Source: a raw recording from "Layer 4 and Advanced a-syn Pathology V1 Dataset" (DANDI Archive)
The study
Alpha-synuclein preformed fibrils, which seed Lewy-like aggregates, were injected into mouse primary visual cortex (V1), and neuronal calcium was imaged there in live mice months later. This mouse is from the Thy1-jRGECO1a group, imaged at a late stage.

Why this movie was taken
It is one of many recordings collected to follow neuronal activity in V1; nobody chose it for what it shows. It is a run labelled DG (read as drifting gratings), 11 months after injection. Stimulus times are not stored, and the file does not say whether this mouse received fibrils or was a control. Two-photon imaging of jRGECO1a, a red calcium indicator in excitatory neurons that brightens when they fire; it does not label aggregates. Left: fluorescence, fixed contrast. Right: same field, rise above each pixel's 30th percentile in this clip, 0% (black) to +39% (white); fine speckle is noise, embossed edges are tissue motion. The clip is an excerpt (raw frames 630-1229 of 1500, recorded at 10 per second), 150 frames over 59.6 s, each averaging 4 raw frames, rigidly aligned and smoothed, so brief events are blurred. Bleaching not corrected. Scale not recorded; the view may be rotated or mirrored.

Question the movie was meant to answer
Which cells or areas in this field change in calcium signal during the run, when, and are any changes shared across the field?

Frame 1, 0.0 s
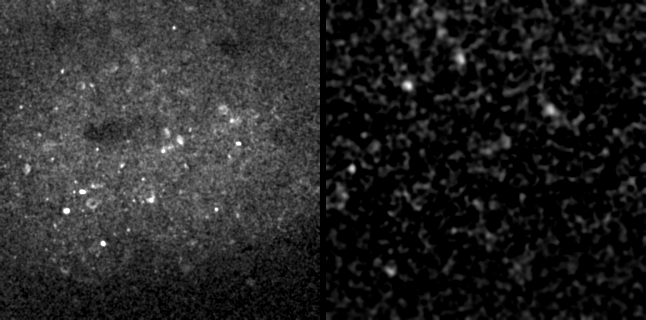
Excitatory neurons of the primary visual cortex fill this field, with their cell bodies set among a mesh of dendrites and axons. When a neuron fires, calcium enters through voltage-gated channels, binds jRGECO1a and raises its fluorescence within a fraction of a second; pumps and exchangers then clear the calcium more slowly. In healthy V1, drifting gratings drive neurons selectively by orientation and direction, so each stimulus should recruit a scattered subset, while arousal or locomotion can shift many cells together. The study asks whether seeded alpha-synuclein pathology alters this activity, but this mouse's treatment is unknown.

At this moment the network is mostly near its baseline, with sparse activity. A few compact, soma-sized spots, including three in the upper part of the close-up, stand well above their own resting level, probably neurons that have just fired; a weaker patch near the centre may be a cell or neuropil. Ring-shaped cells reflect indicator in cytoplasm around a dimmer nucleus. The small, very bright puncta show no matching rise, so their brightness is not evidence of firing; they could be indicator accumulated in lysosomes or age-related lipofuscin. The dark patch is probably the shadow of a blood vessel.

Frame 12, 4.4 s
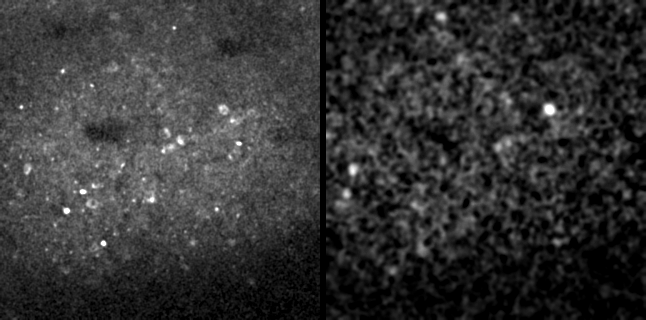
Individual neurons fire on their own schedules, so the active set keeps changing. The ring-shaped neuron upper right of centre climbs over the first two seconds and stays high to 4.4 s. In Thy1-jRGECO1a mice the signal halves within 0.1-0.2 s of the last response peak (PMC6181368), so that cell is probably firing repeatedly. A neuron above the vessel shadow is active at the start, falls low by 1.6-2.0 s, then fires again at 2.8-3.6 s. Another, beside the ringed cell below the shadow, jumps by 1.6 s and fades over the next two seconds. That is much slower than the indicator clears, so its firing probably tapers off rather than ending with one burst. By 4.4 s two cells near the left edge and one near the top are up instead.

At 4.4 s the surrounding neuropil also brightens weakly across much of the field, sparing the vessel shadow; a fainter, brief version came at 1.6 s. This could be shared input from a grating or arousal, but slight axial movement could mimic it.

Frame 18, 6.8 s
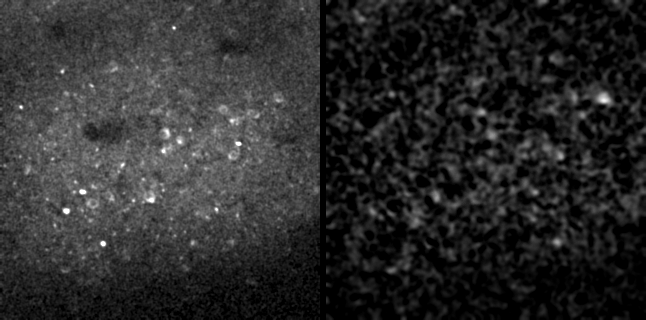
Activity passes from one small set of neurons to another while the shared background signal subsides. The ringed neuron upper right of centre stays strongly active to 5.6 s, then steps down through 6.0 and 6.4 s and is close to the background only after 6.8 s. A fall spread over more than a second outlasts the indicator's own decay, so its firing probably tapers off rather than stopping at once. A cell below the vessel shadow fires briefly at 4.8-5.2 s, and a close pair near the centre fades by 6.0 s.

As the ringed neuron winds down, a cell below it is strongly up at 6.0-6.4 s, together with one much farther right that peaks at 6.4 s; the first has about halved by 6.8 s, while the second is still up. Such a handover could follow a change of grating direction, but without stimulus times spontaneous firing fits equally well.

The neuropil rise peaks at about 5.2 s, then fades broadly by 6.8 s. A second or more of elevation suits summed dendritic and axonal activity, though slow axial drift remains possible.

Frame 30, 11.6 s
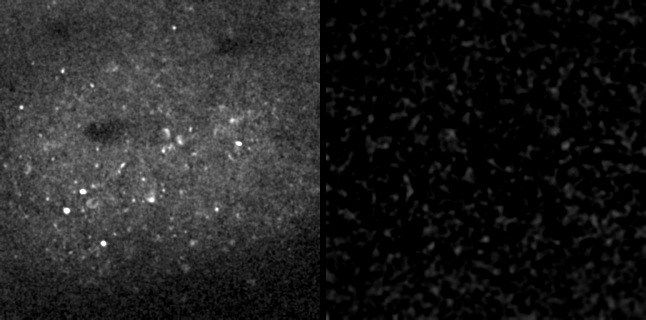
A few neurons keep firing until about 10 s, then the whole network falls quiet. A compact cell below the vessel shadow bursts at 7.2-7.6 s. The large ringed neuron right of the shadow rises by 7.6 s, stays elevated to 10.0 s with a weaker moment at 9.2 s, and is nearly down at 10.8 s, so it probably fired repeatedly. A cell beside a bright punctum below centre is up from 7.6 to 9.2 s. The lower ringed neuron of the upper-right group flares for about a second around 8.4 s, as expected of one short burst. Their different durations argue against a single synchronous event, though some could share a stimulus.

A weak neuropil rise peaks at 9.6 s, about four seconds after the last one, and fades by 10.8 s. At 11.6 s the background falls further and no cell stands out. Several ringed somata are harder to see, but a cell that relies on calcium-bound indicator also dims when it stops firing, and the bright, unresponsive puncta keep their usual pattern. A real lull is therefore likely, although a small axial shift cannot be excluded.

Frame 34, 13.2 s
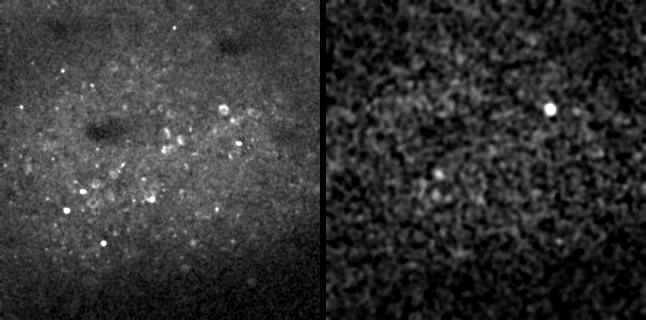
Firing picks up again in a few neurons as the field recovers from its dip. The ringed neuron upper right of centre, probably the one that held the early plateau, is lost in the background through 12.4 s, emerges at 12.8 s and is near the top of the display range at 13.2 s. A climb over two successive frames suggests several spikes adding calcium faster than it is cleared. Two cells below the vessel shadow also rise from 12.8 s, more weakly, so they may share an input with it, but three cells starting together once is thin evidence.

The neuropil stays low at 12.0 s, then brightens across most of the field from 12.4 to 13.2 s, again about four seconds after the previous rise. Ringed somata grow clearer with it while the bright, unresponsive puncta keep the same pattern, so shared dendritic and axonal activity is a better explanation than tissue returning to the imaging plane. The ringed neuron's much larger rise, not matched by its neighbours, is most likely genuine firing.

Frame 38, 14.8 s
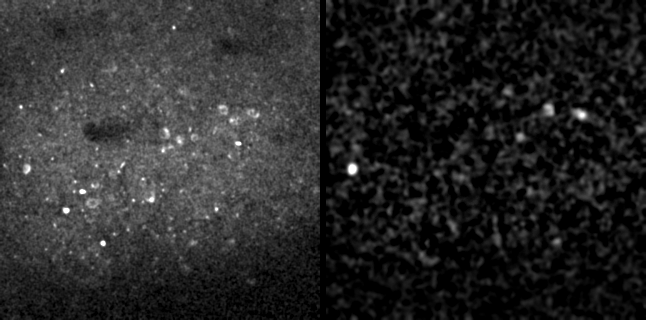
Activity passes to a new set of neurons while the upper-right ringed neuron winds down. That neuron stays strongly active through 14.4 s and drops clearly by 14.8 s, so its firing probably slowed or stopped then. The two cells below the vessel shadow that began with it fade by about 14.0-14.4 s, weakening the case for one shared drive. A neighbour of theirs flares at 13.6-14.0 s and is largely down by 14.8 s, as expected of a short burst, whereas the neuron near the left edge appears at 14.0 s and is still high at 14.8 s, so it is probably still firing.

A small neuron to the right of the ringed one rises from 14.4 s and is strong at 14.8 s as the latter fades. It is not the far-right cell of the handover near 6 s, so this resembles that episode only in outline. Different grating preferences could produce both, but two instances without stimulus times prove little.

The neuropil rise peaks at 13.6 s and then fades while the bright, unresponsive puncta hold their pattern, so falling neuropil activity is the likelier cause, although slight axial motion remains possible.

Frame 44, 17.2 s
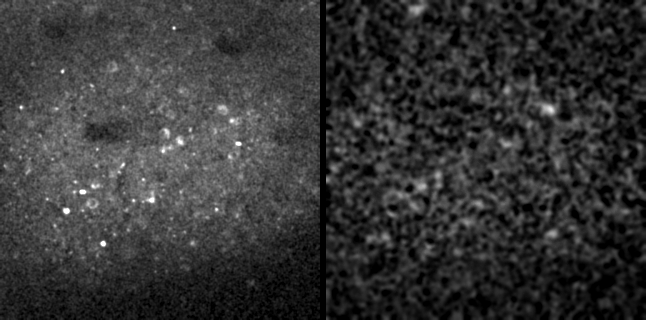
The active set winds down to a brief lull, then a field-wide brightening follows. The neuron near the left edge falls slowly after 14.8 s, is still clearly raised at 16.0 s and is near baseline by 16.8 s; that is far longer than the indicator takes to clear, so its firing probably tapered off. The small cell to the right of the upper-right ringed neuron is strong at 15.2 s and gone by 16.4 s. Another small cell right of centre peaks at 15.2 s and is nearly down by 15.6 s, as expected of one short burst. No strong replacements appear; a few spots at 15.6-16.4 s are weak.

The neuropil begins to rise at 16.8 s and is clearly raised across most of the field at 17.2 s, when the upper-right ringed neuron also brightens. This comes on the same four-second interval as the previous rises, which favours a shared, regularly timed input. However, the tissue pattern is also slightly altered around 16.4-17.2 s, so movement may contribute, and that neuron's renewed rise is less secure evidence of firing than its earlier ones.

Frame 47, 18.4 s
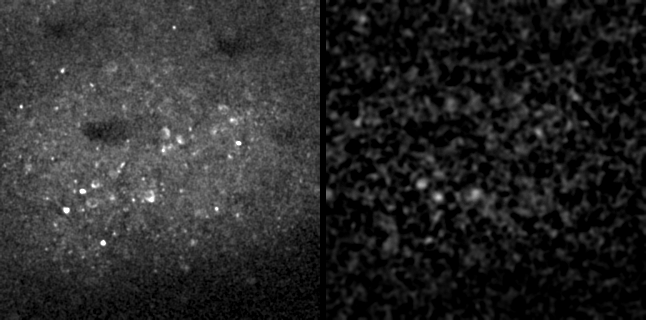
A few neurons below the vessel shadow become active one after another as the shared background signal peaks and collapses. The first, a ringed cell among the bright puncta, jumps at 17.6 s, stays high at 18.0 s and is fading by 18.4 s. A close neighbour appears at 18.0 s, and the cell beside the punctum below centre is faint then and clearer at 18.4 s. The staggered starts argue against one synchronous burst, though local connections or a shared stimulus could still link them. A second neuron near the left edge, well above the one that fired at 14-16 s, is up only at 17.6-18.0 s, suggesting a short burst.

The neuropil peaks at 17.6 s, four seconds after the previous peak, then drops sharply by 18.4 s. The upper-right ringed neuron fades by 18.0 s, but its outline also weakens, so this could be the end of firing or a slight axial shift. Such a shift makes the third cell's late rise less secure; the first cell's jump, before most of this change, is probably real firing.

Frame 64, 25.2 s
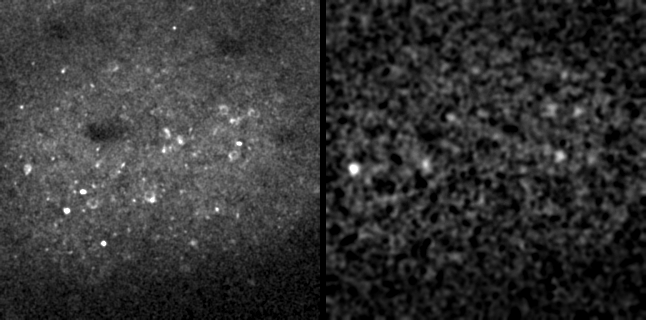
The network passes through a quiet stretch broken by one isolated burst, then several neurons and the surrounding neuropil rise together. The active cells below the vessel shadow are down by 19.6 s, when the neuropil reaches its lowest level so far. The bright, unresponsive puncta keep their usual pattern, so this is more likely a real lull than a loss of focus. A weak, diffuse rise at 21.6 s recruits no clear soma, yet it falls four seconds after the last peak, give or take a frame, as a weak response to the same regular drive would. A neuron beside the vessel shadow stands out alone at 22.4-23.6 s. With no matching neuropil rise it is probably genuine local firing lasting about a second.

By 25.2 s the neuropil is raised broadly, again on that interval, and the left-edge neuron far exceeds it, with weaker rises in a cell below the shadow and several upper-right ringed neurons. Shared visual or arousal drive could recruit them together. The upper-right rings have also regained sharp outlines, so refocusing may add to their rise; the left-edge neuron's strong signal is better evidence of firing.

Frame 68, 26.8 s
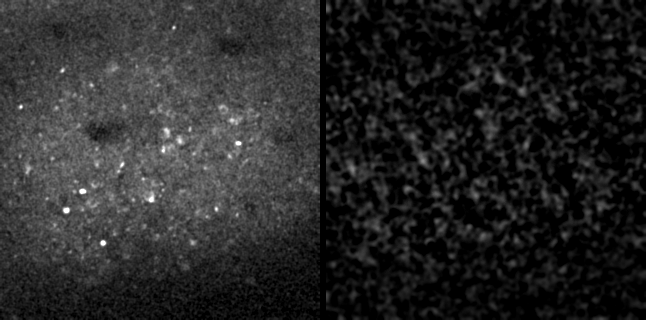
The active neurons wind down one by one while the shared neuropil signal peaks and then collapses. The left-edge neuron stays high at 25.6 s, then steps down through 26.0 and 26.4 s to less than half its peak by 26.8 s. That slow decline outlasts the indicator's decay, so its firing probably tapers off rather than stopping abruptly. The cell below the vessel shadow has already faded into the background by 25.6 s. Of the upper-right ringed neurons, the lower one lasts longest, but none stands out strongly by 26.0 s.

The neuropil is strongest at 25.6-26.0 s, when the ringed somata are already losing their rise and some of their outlines. Simple refocusing should lift both together, so some shared dendritic and axonal activity is plausible. By 26.8 s the field is low, but the bright puncta have dimmed slightly and the lower ring has lost its outline. Axial movement therefore probably deepens the fall, and the quiet may not be wholly neural.

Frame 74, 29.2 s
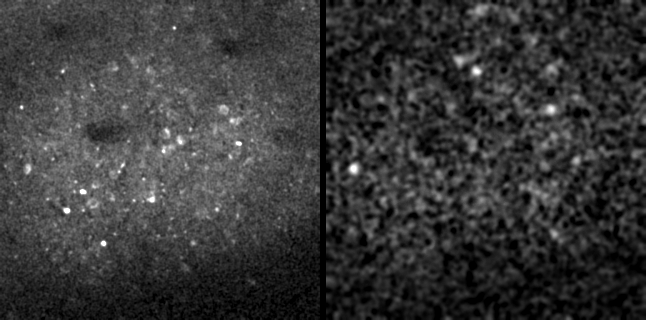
One neuron near the top of the field builds a sustained response while the rest of the network is quiet, then the shared background signal returns. That neuron is faint at 27.2 s, climbs to a maximum at 28.4-28.8 s and is only slightly lower at 29.2 s, as expected when repeated spikes add calcium faster than it is cleared. It climbs while the neuropil falls to its lowest at 28.0-28.4 s, so refocusing is an unlikely cause and genuine firing is likely. The upper-right ringed neuron flickers on at 27.2 s and is gone by 28.0 s, suggesting a short burst.

From 28.8 s the neuropil rises broadly, and the upper-right ringed neuron and left-edge neuron rise with it, much as the left-edge neuron did near 25 s. The background has now risen every four seconds since the start, near 1.6, 5.2, 9.6, 13.6, 17.6, 21.6 and 25.6 s. Timing this regular points to repeated stimulus presentation, and in mouse V1 neuropil responds reliably to moving gratings (PMC5519560). Rhythmic movement is less likely, because the bright, unresponsive puncta do not brighten and dim with the cycle, but it is not excluded.

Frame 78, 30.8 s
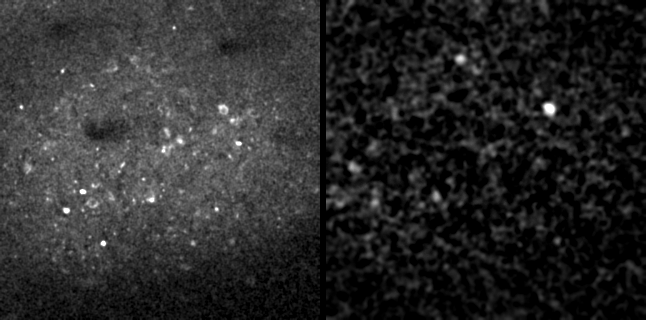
The upper-right ringed neuron fires strongly while the shared background signal collapses around it. It climbs from 29.2 s to the top of the display range by 30.0 s and stays there through 30.8 s, so repeated spikes are probably adding calcium about as fast as it is cleared. Its neighbours show no such rise and the neuropil falls steadily after 29.6 s, so refocusing alone cannot explain it, and the firing is more secure than it looked at 29.2 s.

The left-edge neuron, up with it at 29.2 s, is already falling at 29.6 s and down at 30.0 s, so the two do not share one time course; it is rising again by 30.8 s. A small cell below the vessel shadow rises from 29.6 s, peaks at 30.0-30.4 s and fades by 30.8 s, fitting a burst. Near the top, the sustained responder declines while its close neighbour, which joined at 29.2 s, outlasts it.

These separate time courses, under one falling background, show that individual inputs shape each cell's firing more than the shared drive does.

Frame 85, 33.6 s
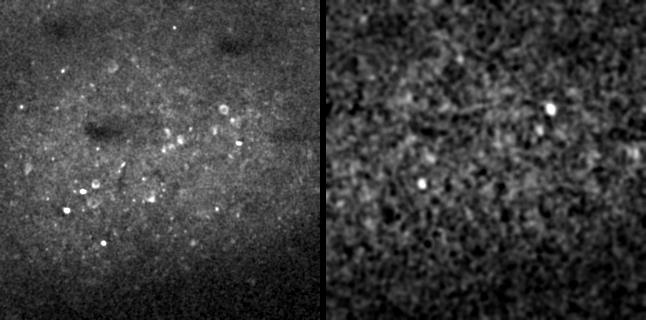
The upper-right ringed neuron ends its long burst, then fires again as the next shared background rise begins. It stays very strong through 31.6 s, falls sharply by 32.4 s and is at baseline at 32.8 s. Its dim ring is still visible then, so it probably stopped firing rather than leaving the imaging plane. By 33.6 s it is strong again and far exceeds the background rise, as expected of renewed spiking.

The left-edge neuron climbs from 30.8 s to a peak at 31.6 s and is gone by 32.8 s. The background is fairly low throughout, so this is probably genuine firing. Near the top, the sustained responder's neighbour remains active through 32.8 s and fades slowly, probably with continued firing. A ringed cell among the puncta below the vessel shadow turns on at 32.8 s and strengthens through 33.6 s, starting before the neuropil rises.

The neuropil lifts from 33.2 s and is high at 33.6 s, four seconds after the last peak. This extends the rhythm and favours a regularly timed stimulus over irregular arousal, although no stimulus record confirms it.

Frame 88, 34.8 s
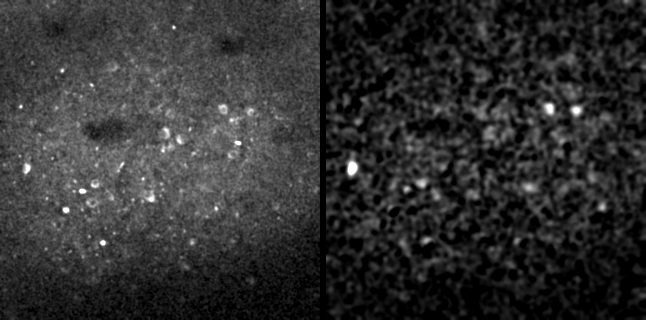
Several neurons are active together while the shared background signal subsides, and new ones join before the old ones finish. The left-edge neuron rises from 33.6 s and grows to its strongest level at 34.4-34.8 s, while the surrounding neuropil falls, so mounting spikes are a better explanation than refocusing. A faint streak above its soma at 34.4-34.8 s could be calcium in a proximal dendrite. The ringed cell below the vessel shadow is high through 34.4 s and starting to fade at 34.8 s, fitting a burst that lasts a second or more.

The upper-right ringed neuron stays at the top of the range through 34.4 s and is only slightly lower at 34.8 s, when the rightmost ringed neuron has climbed to a similar level. The two overlap, so this is not a clean handover. The newly active ring is also not the small cell beside it that followed at 14.8 s, nor the far-right cell near 6 s, so the episodes do not form one recurring sequence. The tissue shifts slightly at 34.8 s, so movement may add to the rightmost ring's rise.

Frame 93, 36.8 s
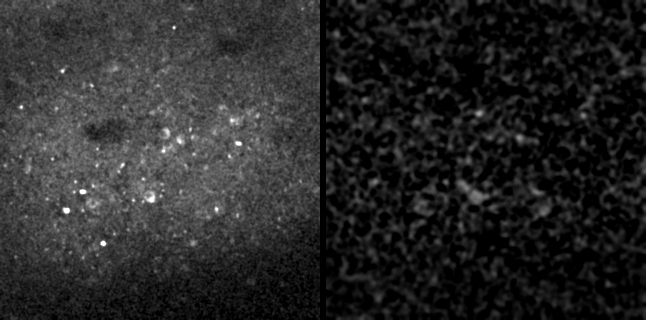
The active neurons fall silent one after another, and one short burst lower right is the only strong new response before a lull. The upper-right ringed neuron drops from strong signal to low by 35.2 s, while the rightmost ringed neuron outlasts it, fading at 35.6 s and almost down by 36.0 s. The left-edge neuron stays high at 35.2 s, has about halved by 36.0 s and is near baseline at 36.8 s, so its firing probably tapered off after 35.2 s.

A small cell beside the lower-right punctum appears at 35.6 s, peaks at 36.0 s and is almost gone by 36.8 s. The surrounding somata change little from 36.0 to 36.8 s, so its decay fits the end of a burst better than refocusing.

The neuropil stays low, but the upper-right rings lose their outlines while two ringed cells below the vessel shadow become clearer. The tissue is recovering from the slight shift at 34.8 s, so movement may exaggerate the upper-right falls, and the lull may not be wholly neural.

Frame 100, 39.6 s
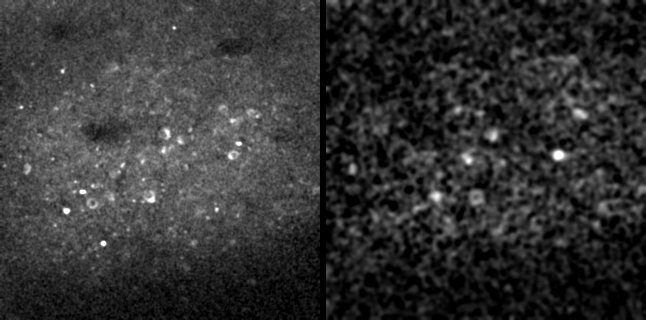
The network leaves its lull as different neurons fire in staggered order. The left-edge neuron starts to rise at 37.6 s and is near the top of the display range by 38.4 s. It holds through 38.8 s, weakens at 39.2 s and has roughly halved by 39.6 s, fitting firing that tapers off. Its main response comes while the background is fairly low, so firing is the likely cause.

Two upper-right ringed neurons are up with it at 38.4 s; the inner one fades by 39.6 s while the outer persists. The lower ring of that group, beside a bright punctum, rises at 39.2 s and is strongest at 39.6 s. Its outline also reappears, so refocusing may contribute, but its rise far exceeds its neighbours'. The ringed neuron right of the vessel shadow and several cells below centre rise more weakly.

The neuropil rises weakly at 37.6-38.0 s, where the four-second rhythm predicts, as the left-edge and upper-right neurons start. It climbs again at 39.2-39.6 s, between the expected times. That extra rise does not break the rhythm but shows that arousal or other activity can add to it; the tissue also shifts slightly near 38.8 s.

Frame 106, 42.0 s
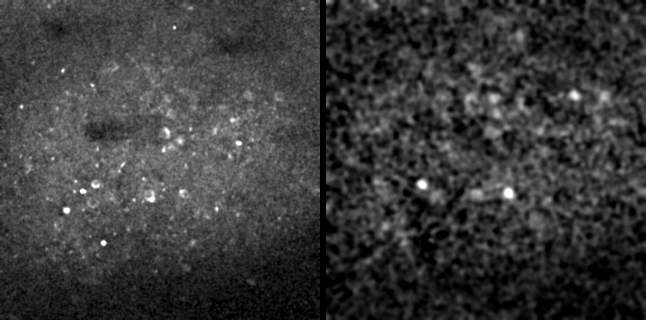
Firing passes through several neurons in staggered order while the neuropil stays raised across the field. The background that began to lift at 39.2 s remains high throughout, the longest elevation so far, and peaks at 42.0 s, close to the time the four-second rhythm predicts. A lasting shared drive, such as arousal added to a stimulus response, would fit this.

The compact cell below the vessel shadow strengthens to a peak at 40.0-40.4 s and is falling by 41.2 s, while the ringed neuron right of the shadow fades more gradually. The upper-right ringed neuron flares at 40.4 s and a cell near the top peaks at 40.8 s, both fitting short bursts.

The strongest response belongs to a neuron right of the large ringed cell below centre. It turns on at 40.8 s and stays near the top of the display range through 42.0 s, probably through repeated spiking. A ringed cell among the left puncta jumps at 42.0 s, while nearby structures barely change from 41.6 s, so firing is likely. Their different onsets within one long background rise show that a shared signal does not synchronise the cells.

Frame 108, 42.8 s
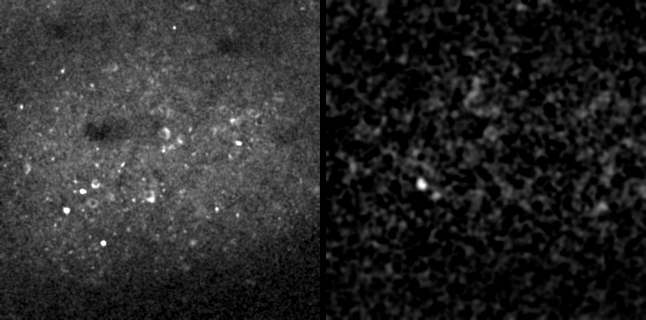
One neuron, the ringed cell among the left puncta, stays strongly active while the rest of the field falls quiet. It holds near the top of the display range through 42.4 s and is only slightly reduced at 42.8 s. Since jRGECO1a clears within a few tenths of a second, that suggests continued spiking. Its ring looks much the same throughout and the background is falling, which strengthens the earlier reading of genuine firing. A small spot beside it stays weakly raised and could be a neighbouring cell or process.

The neuron right of the large ringed cell below centre drops steeply by 42.4 s and shows no clear rise at 42.8 s, fitting clearance after its firing stopped. The upper-right ringed neuron has already faded.

The neuropil falls in two steps, mostly by 42.8 s, ending its long elevation. Several ringed somata grow fainter with it, but the bright, unresponsive puncta keep their usual pattern, so the fall is probably largely neural, with some contribution from axial movement still possible.

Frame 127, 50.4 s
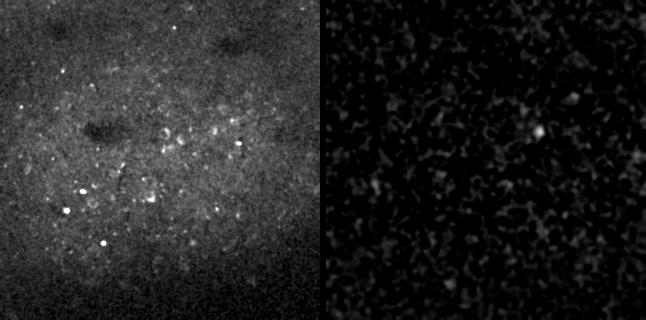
The network falls almost silent, then a shared rise brings two neurons back briefly before a long sparse stretch. The ringed cell among the left puncta loses its signal by 43.6-44.0 s, so its firing probably stopped soon after 42.8 s. No soma stands out at 44.0-45.2 s, when the neuropil falls to one of its lowest levels although the bright puncta keep their pattern.

At 45.6-46.0 s the left-puncta neuron fires strongly again, the upper-right ringed neuron rises with it more weakly, and the neuropil lifts across the field. All three subside from 46.4 s. The return of both neurons with the neuropil, four seconds after the 42.0 s peak, suits a shared stimulus exciting the cells that prefer it.

The neuropil lifts again at 49.2-49.6 s, on the same interval, yet only the lower right ring rises visibly above it. By 50.4 s the neuropil has fallen and a compact neuron in the upper-right group brightens alone, so genuine local firing is likely. The rhythm therefore continues through this quiet stretch, but each rise recruits few neurons.

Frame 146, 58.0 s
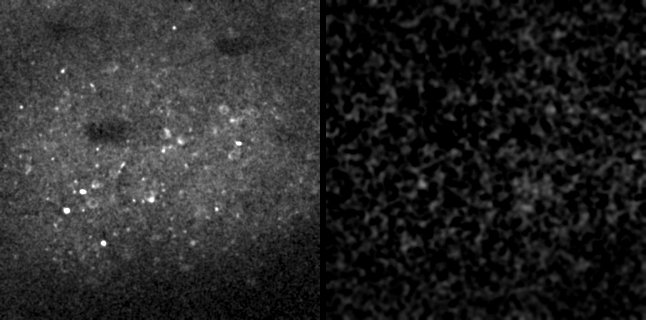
The network stays sparse, with one strong burst before a weak shared rise. The compact upper-right neuron fades from 50.8 s and is silent by 51.6 s, fitting a short burst, although the neuropil is also low then. At 52.0-52.8 s two weaker responders appear, a neuron at the far left edge and a small cell near the lower-left punctum. The second is raised again at 54.8-56.8 s, perhaps through intermittent firing. At 54.4-54.8 s the lower right ring rises only weakly.

The cell beside the punctum below centre is barely up at 54.4 s, is strong at 54.8 s, stays near the top of the display range at 55.2-55.6 s and is gone by 56.4 s. Its neighbours show no matching rise, so it probably fired repeatedly for about a second before calcium was cleared.

The neuropil lifts faintly at 53.2-53.6 s, again on the four-second beat, and by 57-58 s it is weakly raised once more, most clearly in a diffuse patch lower right. Local dendritic and axonal activity could cause this, but so could refocusing. The upper-right rings are now well outlined yet lack strong rises, so those neurons are probably truly quiet, not merely out of plane.

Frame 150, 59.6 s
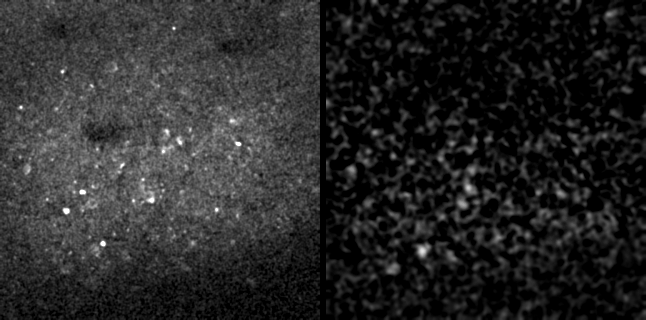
The left-edge neuron fires one last strong burst, while the rest of the network stays sparsely active. It is near baseline at 58.0 s, switches on at 58.4 s, peaks at 58.8 s, is still strong at 59.2 s and has about halved at 59.6 s. Its soma stays visible as the signal falls, so declining firing explains the decay better than loss of focus. The upper-right ringed neuron rises modestly, mainly at 58.4 s, so the earlier view that this group was in focus but quiet holds only up to 58.0 s.

The weak neuropil rise lasts through about 58.8 s, then fades mainly in the upper field. The pattern of bright puncta shifts at 58.8-59.6 s as faint spots appear below centre and near the lowest bright punctum, so tissue movement could produce those late changes.

Across the clip, strong responses are mostly individual and staggered. Weaker shared rises return about every four seconds, mostly while the unresponsive puncta stay steady, so much of that shared signal is probably neural and probably stimulus-timed, with movement adding at certain moments.

